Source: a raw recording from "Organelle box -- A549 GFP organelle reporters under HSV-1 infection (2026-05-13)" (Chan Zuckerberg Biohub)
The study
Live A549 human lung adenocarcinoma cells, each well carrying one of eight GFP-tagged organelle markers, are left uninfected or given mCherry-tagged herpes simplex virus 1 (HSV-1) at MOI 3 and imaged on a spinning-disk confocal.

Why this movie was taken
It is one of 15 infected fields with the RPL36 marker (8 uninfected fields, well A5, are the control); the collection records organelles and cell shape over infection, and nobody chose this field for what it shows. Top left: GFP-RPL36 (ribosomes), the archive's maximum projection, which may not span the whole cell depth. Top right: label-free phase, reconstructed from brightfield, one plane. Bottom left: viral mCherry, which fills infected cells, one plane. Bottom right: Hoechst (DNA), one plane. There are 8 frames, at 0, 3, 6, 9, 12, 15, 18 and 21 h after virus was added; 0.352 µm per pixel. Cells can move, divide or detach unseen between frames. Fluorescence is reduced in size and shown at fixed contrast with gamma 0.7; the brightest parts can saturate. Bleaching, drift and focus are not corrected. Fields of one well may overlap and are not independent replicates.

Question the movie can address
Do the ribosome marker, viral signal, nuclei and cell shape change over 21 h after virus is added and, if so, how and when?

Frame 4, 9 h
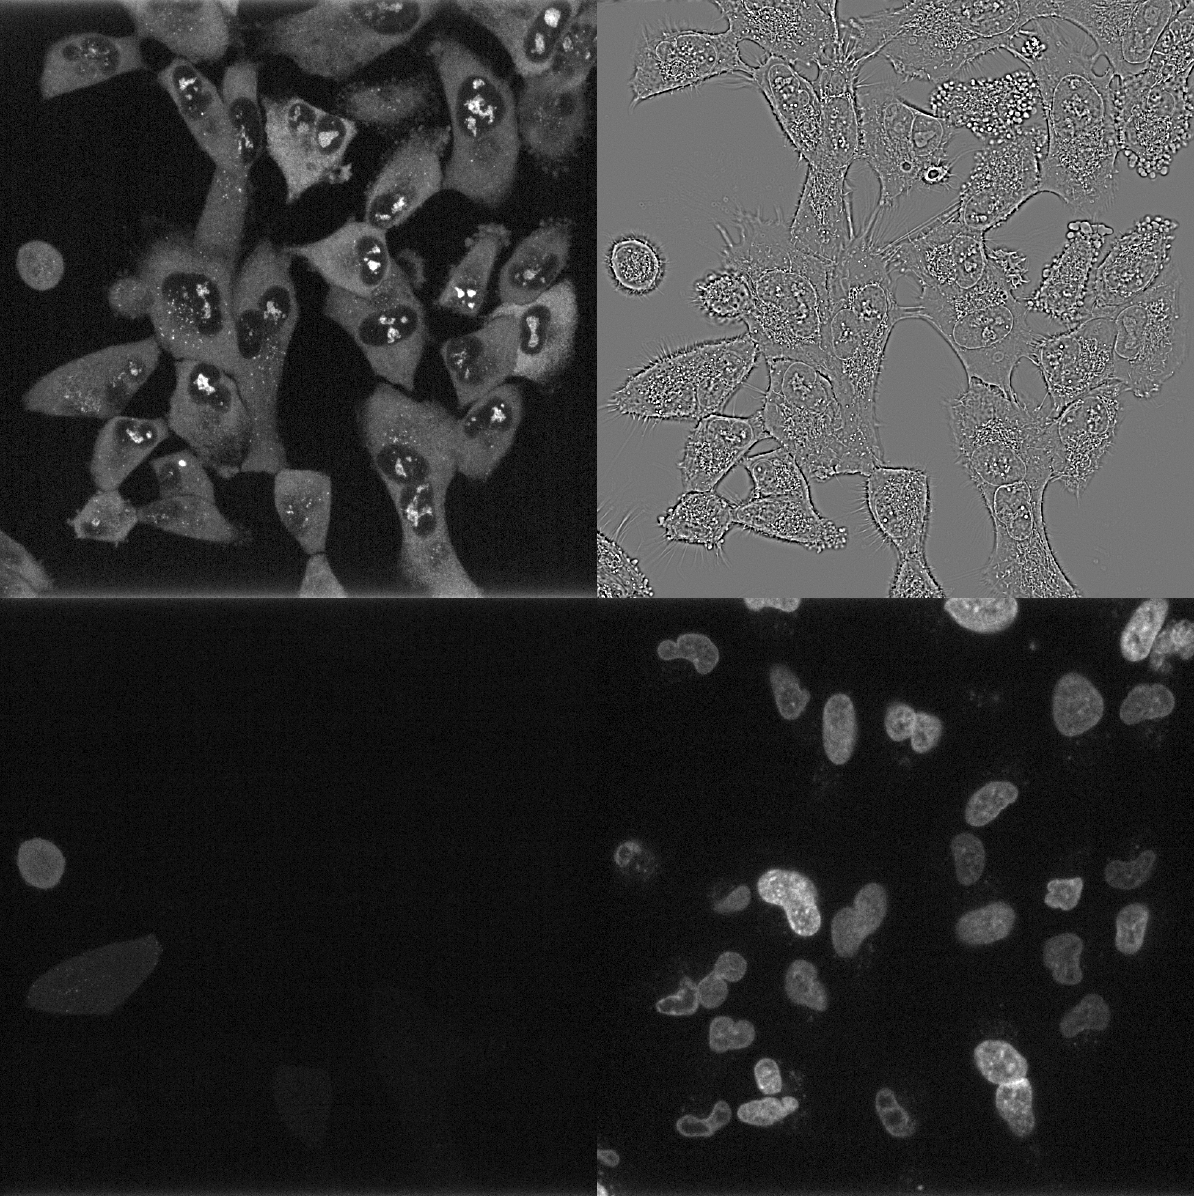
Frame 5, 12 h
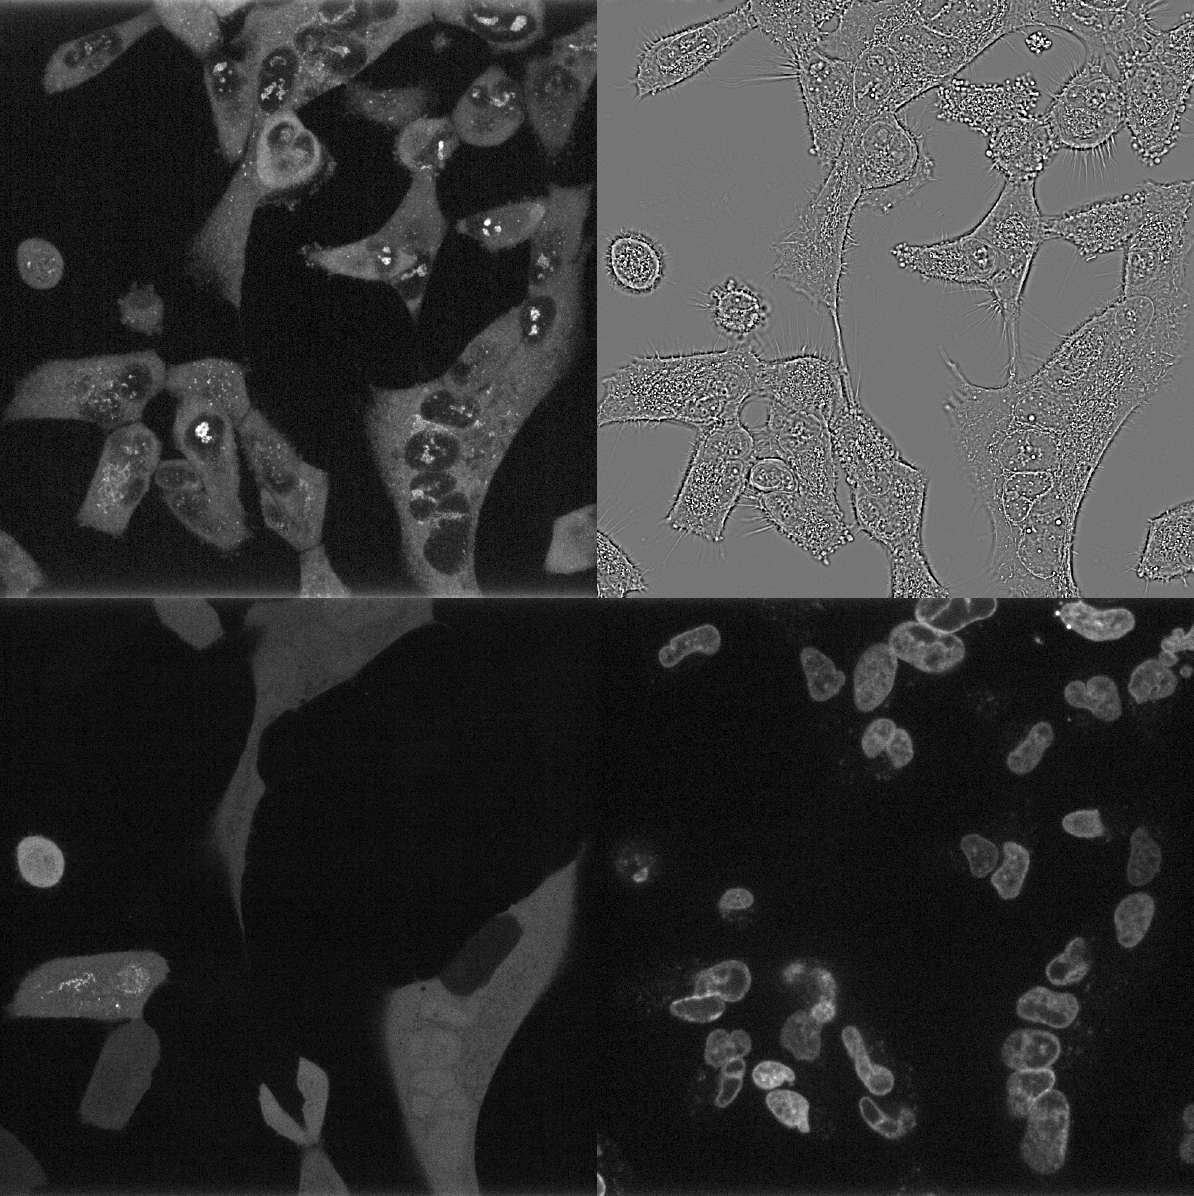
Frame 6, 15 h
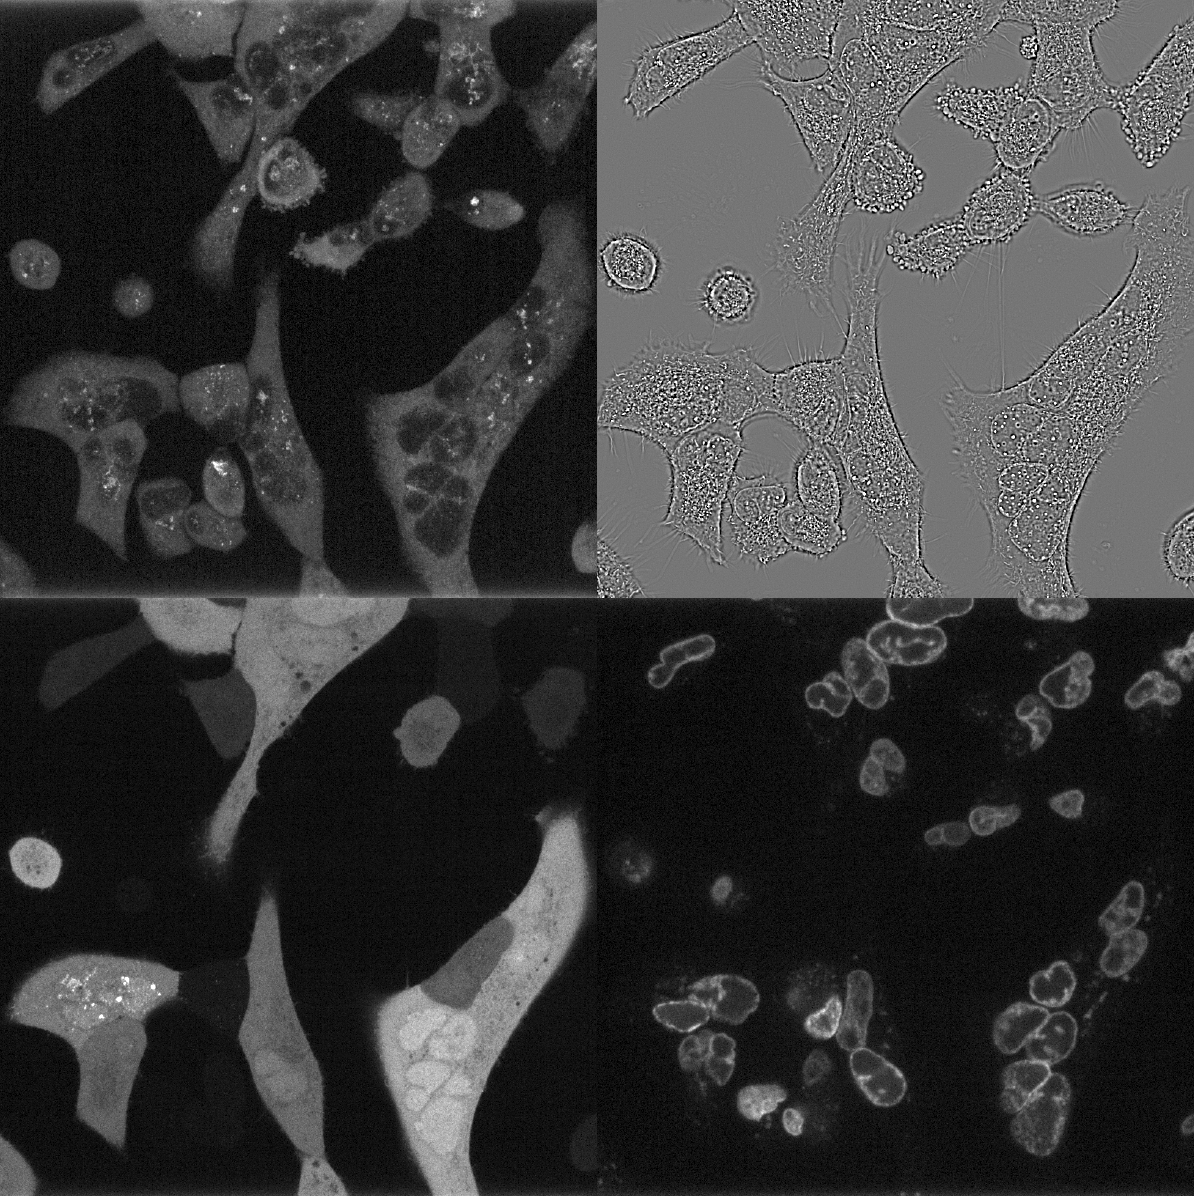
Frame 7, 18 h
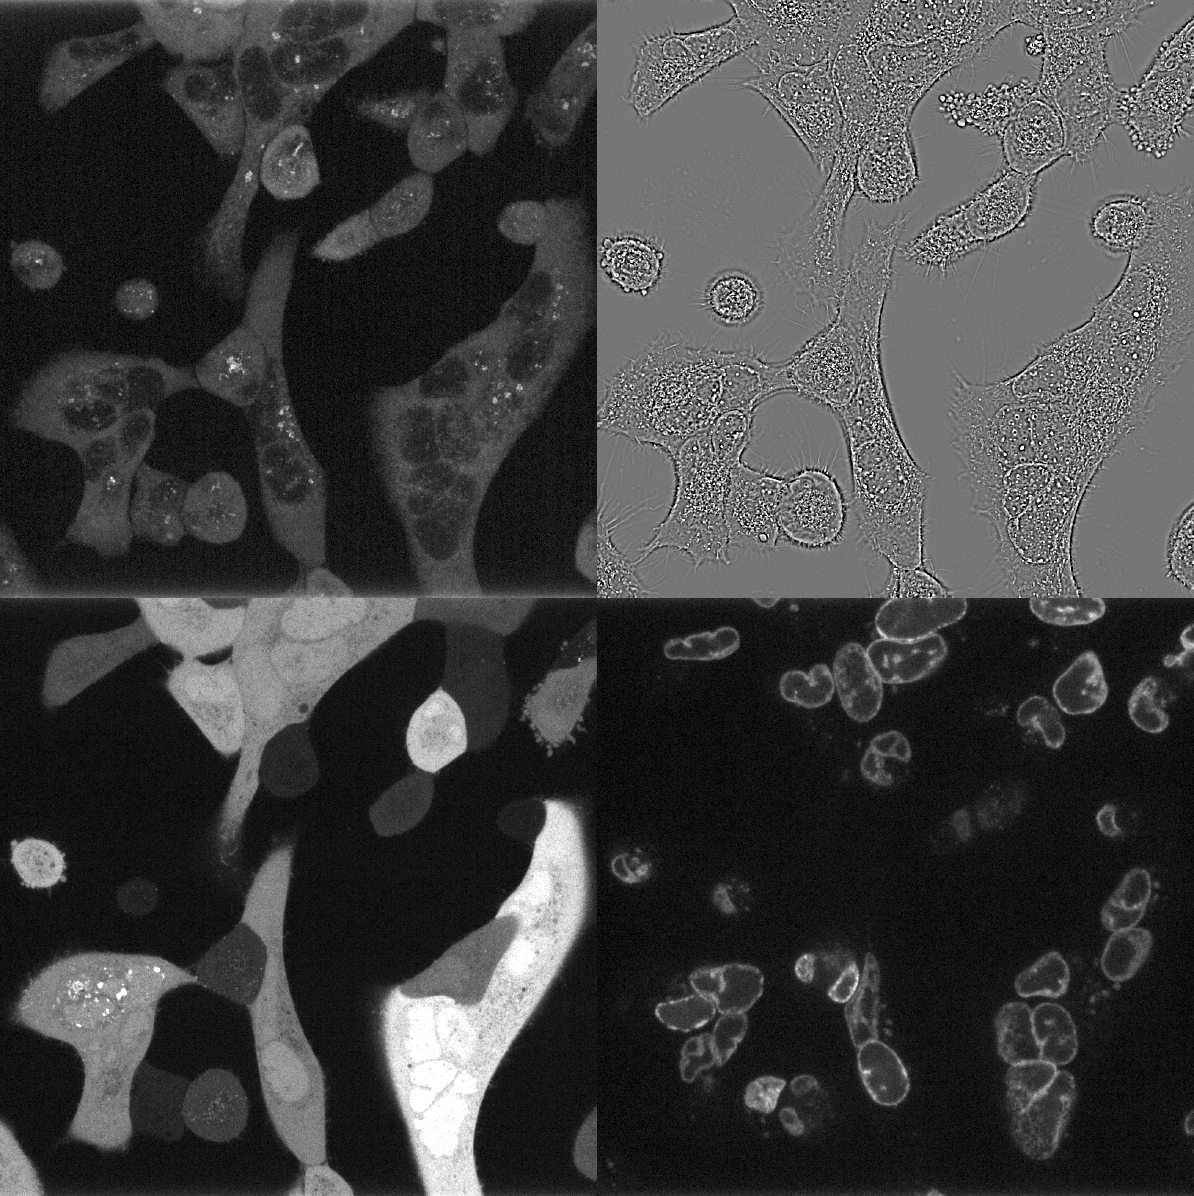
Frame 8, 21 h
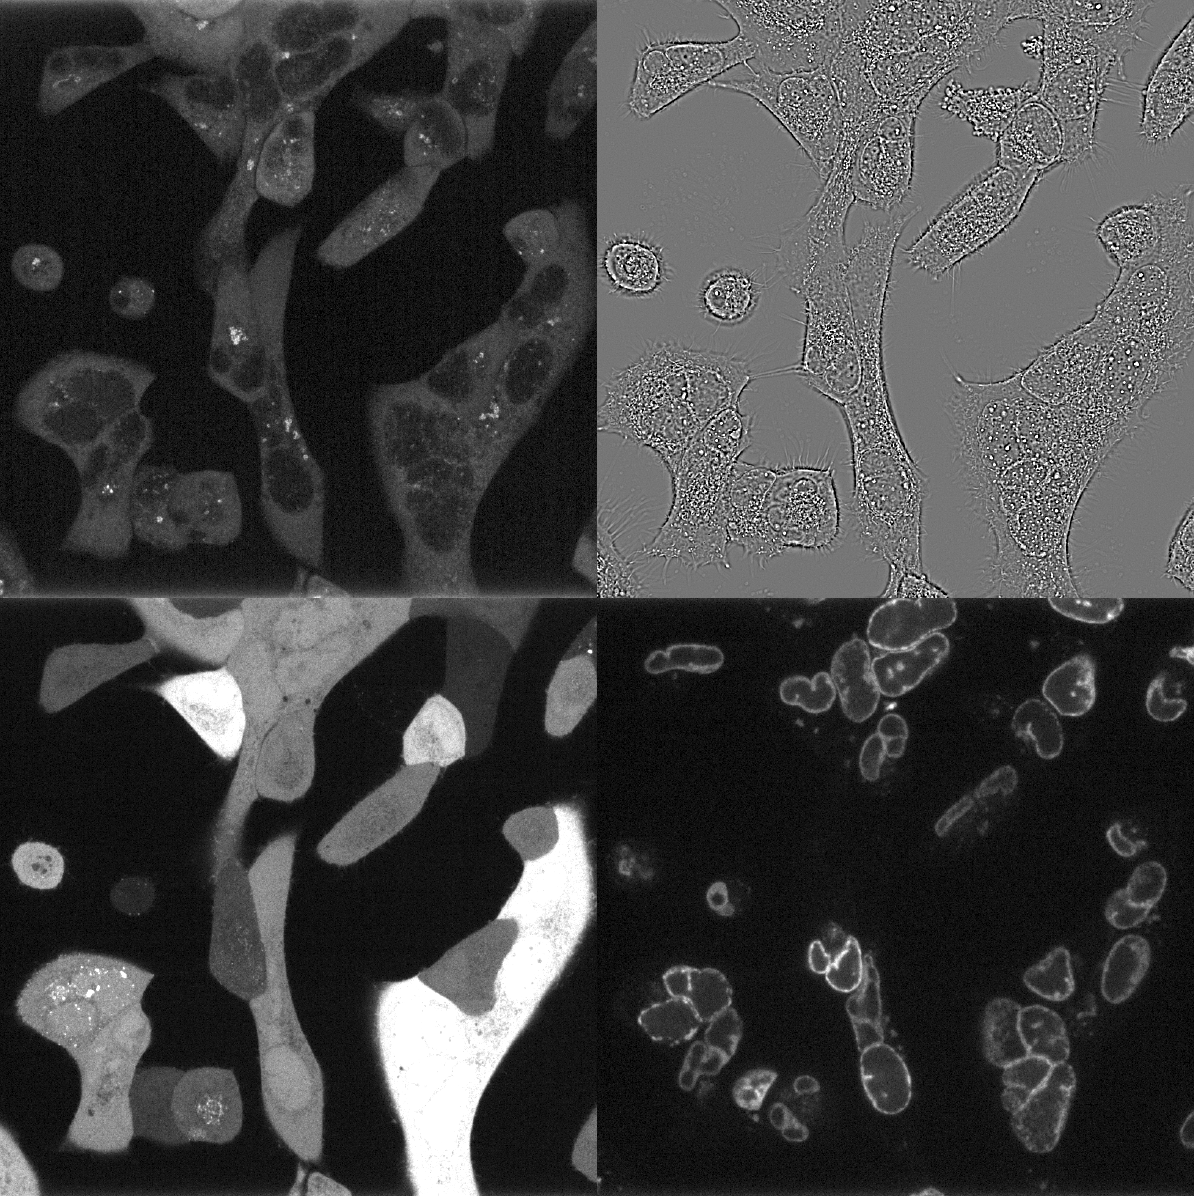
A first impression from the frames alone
A cell nearly surrounded by a syncytium resists fusion for at least 9 h while expressing virus itself. Seen: from 12 to 21 h this cell keeps a sharp mCherry step against the syncytium, while its shape changes from an elongated oval to a broad wedge. Its own mCherry rises until 18 h and then barely changes as the neighbour saturates. Known: HSV-1 fusion needs gD receptors on the target, and infection can reduce surface nectin-1. Inference: either the cell lacked receptor from the start, or its own infection made it refractory. The long shared border makes chance lack of contact an unlikely explanation.

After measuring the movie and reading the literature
One infected cell stays unfused beside a syncytium
A herpes-infected lung cell pressed into the side of a large fused cell mass kept its contents separate from 12 to 21 hours, although the same mass appeared to swallow another, less infected neighbour between 12 and 15 hours; why this cell did not fuse was not tested.

What could not be tested comes first. There is no z-stack, dye transfer, receptor or glycoprotein staining, so the cause of non-fusion is open. One test came out against my earlier reading: most neighbouring borders do not demonstrably persist.

HSV-1 can fuse infected cells with neighbours, and freely spreading viral mCherry should even out after fusion. A multinucleated mass forms at lower right between 9 and 12 h, and one nucleated cell remains set into its flank. At all four frames from 12 to 21 h it stays darker: 0.030 vs 0.153, 0.201 vs 0.496, 0.270 vs 0.846, 0.278 vs at least 0.977. The border step is 0.46-0.74, against 0.17-0.35 on within-cytoplasm lines. The last two syncytium values are clipped; the cell's are not, and the first two frames are clip-free. mCherry is a single unaveraged plane, so projection cannot create the step; shown frames are reduced in size and gamma-coded, which I inverted. The cell adjoins the mass on 61-68% of its perimeter, not nearly all.

It shows its own infection: chromatin is marginated at 12 h (rim/centre 1.37, above this field's IQR of 0.85-1.11), later 2.3-2.8. A constant leak is disfavoured, because its increments shrink as the difference grows.

Is it special? Of 12 hand-picked interfaces in four fields of one well, 4 clearly persist, 1 is marginal, 3 look mixed and 4 are unresolved. Holdouts thus recur but are not shown to be the majority. Mixing is detectable: pair A's step falls from 0.76 to 0.18.

A useful internal comparison emerged. Between 12 and 15 h the same syncytium gained a neighbour whose cytoplasm was almost at background (0.015 against 0.012-0.013) and whose nucleus looked smooth; afterwards its territory reads 0.41-0.44. The mass was therefore still fusogenic while the infected cell stayed out. That leans towards refractoriness from the cell's own infection (about 0.45), but it is one cell against one, and pair A, both infected, mixed. Infrequent stochastic fusion (about 0.40) remains nearly as likely; absent receptor (about 0.08) is weak, since the cell was infected.

The nearest paper opened, PMC11164381, reports nectin-1 loss in infected keratinocytes. Exclusion of later virus (PMC9241892) and viral restraint of fusion (PMC8472851) are also known. The record does not mention fusion or strain. What is left is a filmed single-cell example, of modest interest; the next step is a blinded count of partners by infection state across all 15 fields.

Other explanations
1. Fusion is infrequent and stochastic, no refractory state (about 0.40). For: fused and unfused contacts coexist; 4 clear holdouts against 3 mixing among 12. Nothing decisive against. 
2. The cell lacked receptor from the start (about 0.08). Against: it became infected itself. Too little receptor for fusion but enough for entry is not excluded. 
3. Cell above or below the syncytium (about 0.03). Against: single-plane mCherry and Hoechst, cell fills the plane, nucleus in focus beside syncytial nuclei. No z-stack available. 
4. Small or transient pore (about 0.04). A pore open at 12-15 h, when the cell's rise is largest, then closed is not excluded. 
5. Sub-resolution gap, no true contact: not excluded at 0.352 µm per pixel. 
6. Display, clipping or bleaching artefact (under 0.01): the step is present at 12 and 15 h with nothing clipped.

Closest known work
Nearest: PMC11164381 (passages opened). Nectin-1 staining is markedly decreased in HSV-1-infected keratinocytes, and earlier loss in infected lines is cited. Same: a possible route to refractoriness. Differs: no fusion of infected cells followed. Left as new: only the filmed single-cell example in A549 cells; no mechanism. 
PMC9241892 (passages opened): calls gD-dependent superinfection exclusion well documented; studies gD-independent exclusion. Differs: virion entry, not cell fusion; surface nectin-1 did not explain PRV exclusion. 
PMC8472851 (passages opened): syncytial gK mutations suggest gK restrains fusion, but gK/UL20 is also needed for it. No holdout cells. 
PMC13556964 (passages opened): infected cells fuse with adjacent uninfected tumour cells; UL20 hypothesised to prevent fusion. No time-lapse of unfused infected neighbours. 
PMC10892784 (passages opened): strain ANG makes syncytia, through gB. Strain effect. 
Ten searches found no filmed equivalent; older journals are largely outside this search.

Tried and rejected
- My earlier claim that 8 of 12 interfaces persisted: withdrawn. It used point readings, some badly placed; line profiles with a within-cell null leave 4 clear and 1 marginal. 
- My earlier idea that fusion is over by 12 h: rejected, since the same syncytium gained a neighbour between 12 and 15 h. 
- Constant leak as the source of the cell's mCherry: rejected. 
- Clipping as the cause: rejected. 
- Equal mCherry as proof of fusion: rejected, one neighbour of the top syncytium reads 0.23, 1.00, then 2.34. 
- GFP as a border check: uninformative, equal in cell and syncytium. 
- Automatic rim/centre of the late-joining nucleus failed (no region; seed misplaced), so its smoothness is by eye only. 
- Not possible here: z-stack, dye transfer, receptor or glycoprotein staining, known time of infection.

